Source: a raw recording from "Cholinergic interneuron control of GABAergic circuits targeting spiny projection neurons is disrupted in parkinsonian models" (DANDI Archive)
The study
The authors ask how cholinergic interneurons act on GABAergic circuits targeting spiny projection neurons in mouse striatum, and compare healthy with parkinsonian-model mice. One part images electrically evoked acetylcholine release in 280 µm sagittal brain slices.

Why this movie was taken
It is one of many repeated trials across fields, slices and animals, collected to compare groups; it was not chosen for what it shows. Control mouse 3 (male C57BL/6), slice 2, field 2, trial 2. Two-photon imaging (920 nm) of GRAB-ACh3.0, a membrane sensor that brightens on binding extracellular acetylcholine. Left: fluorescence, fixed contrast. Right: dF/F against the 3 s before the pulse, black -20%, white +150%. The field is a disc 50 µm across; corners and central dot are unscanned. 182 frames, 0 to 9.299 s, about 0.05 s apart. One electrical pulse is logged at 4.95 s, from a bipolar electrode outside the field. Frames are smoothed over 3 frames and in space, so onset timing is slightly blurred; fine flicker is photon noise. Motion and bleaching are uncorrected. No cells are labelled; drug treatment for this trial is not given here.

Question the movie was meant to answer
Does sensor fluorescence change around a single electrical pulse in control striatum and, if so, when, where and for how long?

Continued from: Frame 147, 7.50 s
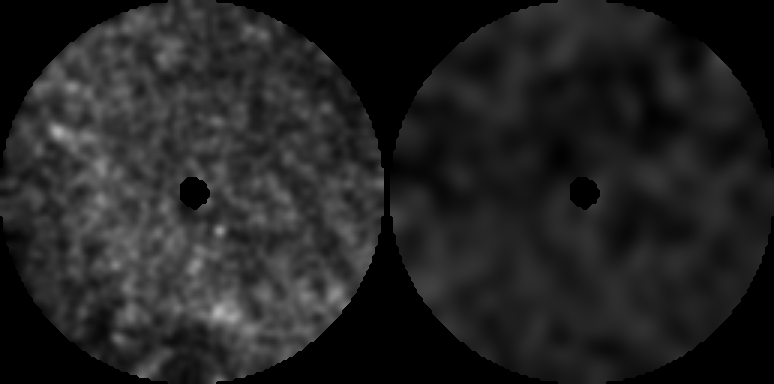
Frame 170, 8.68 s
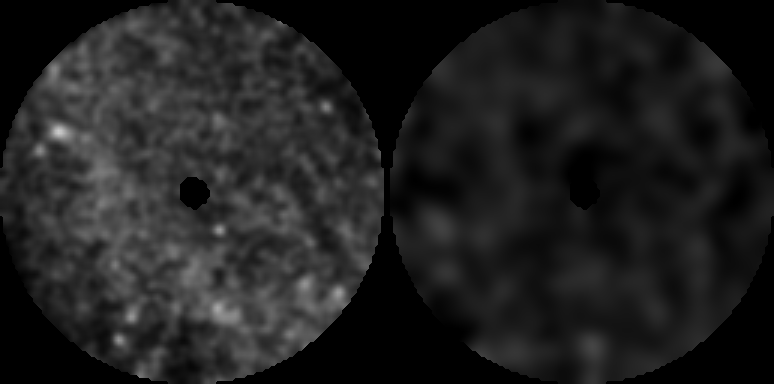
The striatal neuropil stays at rest from about 2.5 to 3.7 s after the pulse, with no second release event. GRAB-ACh3.0 remains near its pre-pulse level. The strongest local brightening, about 25-30% above baseline at 8.27 s, fades within 0.1 s, so it is no firmer evidence of spontaneous release than the flicker before stimulation.

The field as a whole has eased from about 1% to 2-3% below baseline. This continues the slow fade seen before the pulse at no faster a rate, so light bleaching is the likeliest cause and it does not show reduced acetylcholine tone. The darker area beside the unscanned centre at 8.68 s is a single-frame feature at the noisiest margin of the scan and carries no such meaning.

The long quiet shows that this single pulse did not set off visible recurrent or rebound release. Any interneuron firing that continues or has resumed is probably too scattered, and its acetylcholine too quickly broken down, to resolve here.

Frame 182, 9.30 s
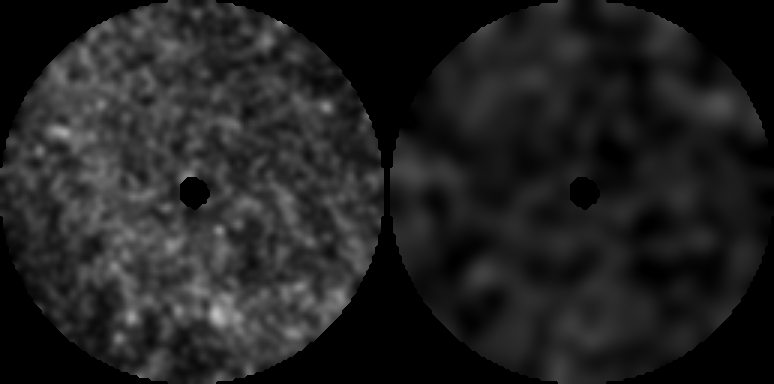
The striatal neuropil ends the recording at rest, 4.3 s after the pulse, with GRAB-ACh3.0 2-3% below its pre-pulse level, as a slow fade would leave it, and no second field-wide release. The slight darkening beside the unscanned centre at 8.68 s is gone by 8.79 s, so it was flicker rather than a fall in acetylcholine tone.

One patch near the rim brightens over the last 0.25 s and reaches about 30% at 9.30 s. The last frame also looks grainier, probably because smoothing has fewer neighbours there. A local spontaneous release cannot be excluded, but brightening of this size also occurs by chance at rest, and the recording stops before its decay could be seen.

In this trial, one pulse was followed by one nearly synchronous acetylcholine transient across the field, peaking within about 0.1 s, halving roughly 0.15 s later and largely gone by 0.7-1 s, except at one site that lagged to about 1.7 s. Acetylcholinesterase probably sets much of that brevity: a drug that inhibits it lengthens such sensor signals in striatal slices (PMC13449880). Without a blocker or a known drug condition, this remains inference here.

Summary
Cholinergic interneuron axons branch densely through striatum. When many sites release together, acetylcholine can briefly outrun acetylcholinesterase, and GRAB-ACh3.0 on nearby membranes brightens. From 0 to 4.83 s the neuropil showed only flicker and a slow fade of about 1% per second, so any spontaneous release was too small or scattered to resolve. A diffuse rise appeared at 4.88 s and covered most of the field by 4.93 s. It peaked around 4.98-5.03 s at a field mean of about 83% above baseline, and up to about 130% in parts of the rim. The signal then sank in place with a decay constant of about 0.2 s. The inner field was near half its peak by 5.14 s, most signal was gone by 5.65 s, and most of the field was at rest by 6.32 s. One patch lagged, still about 25% above baseline near 6.6 s. No second field-wide release followed before 9.30 s. One nearly synchronous volley ended largely by enzymatic breakdown is the likeliest account, but this trial does not test the mechanism.

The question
Yes: fluorescence changed around the pulse. The movie answers clearly for this trial that one transient occurred, covered nearly the whole field and was brief. The flat map through 4.83 s, rise at 4.88-4.93 s, peak at 4.98-5.03 s, decline from 5.09 s and near-rest by 5.65-6.32 s show it. Half-decay took about 0.15 s.

Onset is consistent with the pulse. Undoing the three-frame smoothing puts the first signal in the frame that spans 4.95 s, and three other control fields rise at the same point with the same centre-before-rim pattern, so that pattern is scan order rather than a spreading wave. That repeated timing makes a spontaneous event very unlikely. Without blockers, the movie still cannot say which fibres the pulse excited, and one trial cannot represent all control striatum.

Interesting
1. Two zones lost signal unusually slowly. One lies beside a bright resting spot at the border of the dark territory, the other near the rim beyond the resting streak. Both were near 35% at 5.45 s and near 20% at 5.96 s, when the field mean was 13% and then 4-5%. The first stayed raised beyond 6.6 s. Sustained local excess of this size never occurred at rest here, and was not found above noise in three other control fields. Sensor density alone should not change the decay. Slower clearance or heavier release is likely, but a focal shift is possible; confidence is moderate. Test by repeating trials on the same field, with a reference stain for focus and partial acetylcholinesterase inhibition.

2. Small territories responded weakly at peak and through the early decay. The territory at the edge is dim at rest and probably holds a soma or fibre bundle. The strip beside the resting streak is as bright at rest as its surroundings, so it more likely holds fluorescence that cannot respond, such as internal sensor. Neither implies less acetylcholine. Confidence is moderate. Test with a structural label and saturating agonist.

3. No rebound or clear dip below baseline followed the volley; the field ended 2-3% low, as slow bleaching would leave it. Visible recurrent release is unlikely here (fairly confident), but a pause in interneuron firing could be hidden. Test with cell-attached recordings during imaging, a muscarinic antagonist that blocks the sensor to measure tonic signal, and paired pulses to measure terminal recovery.

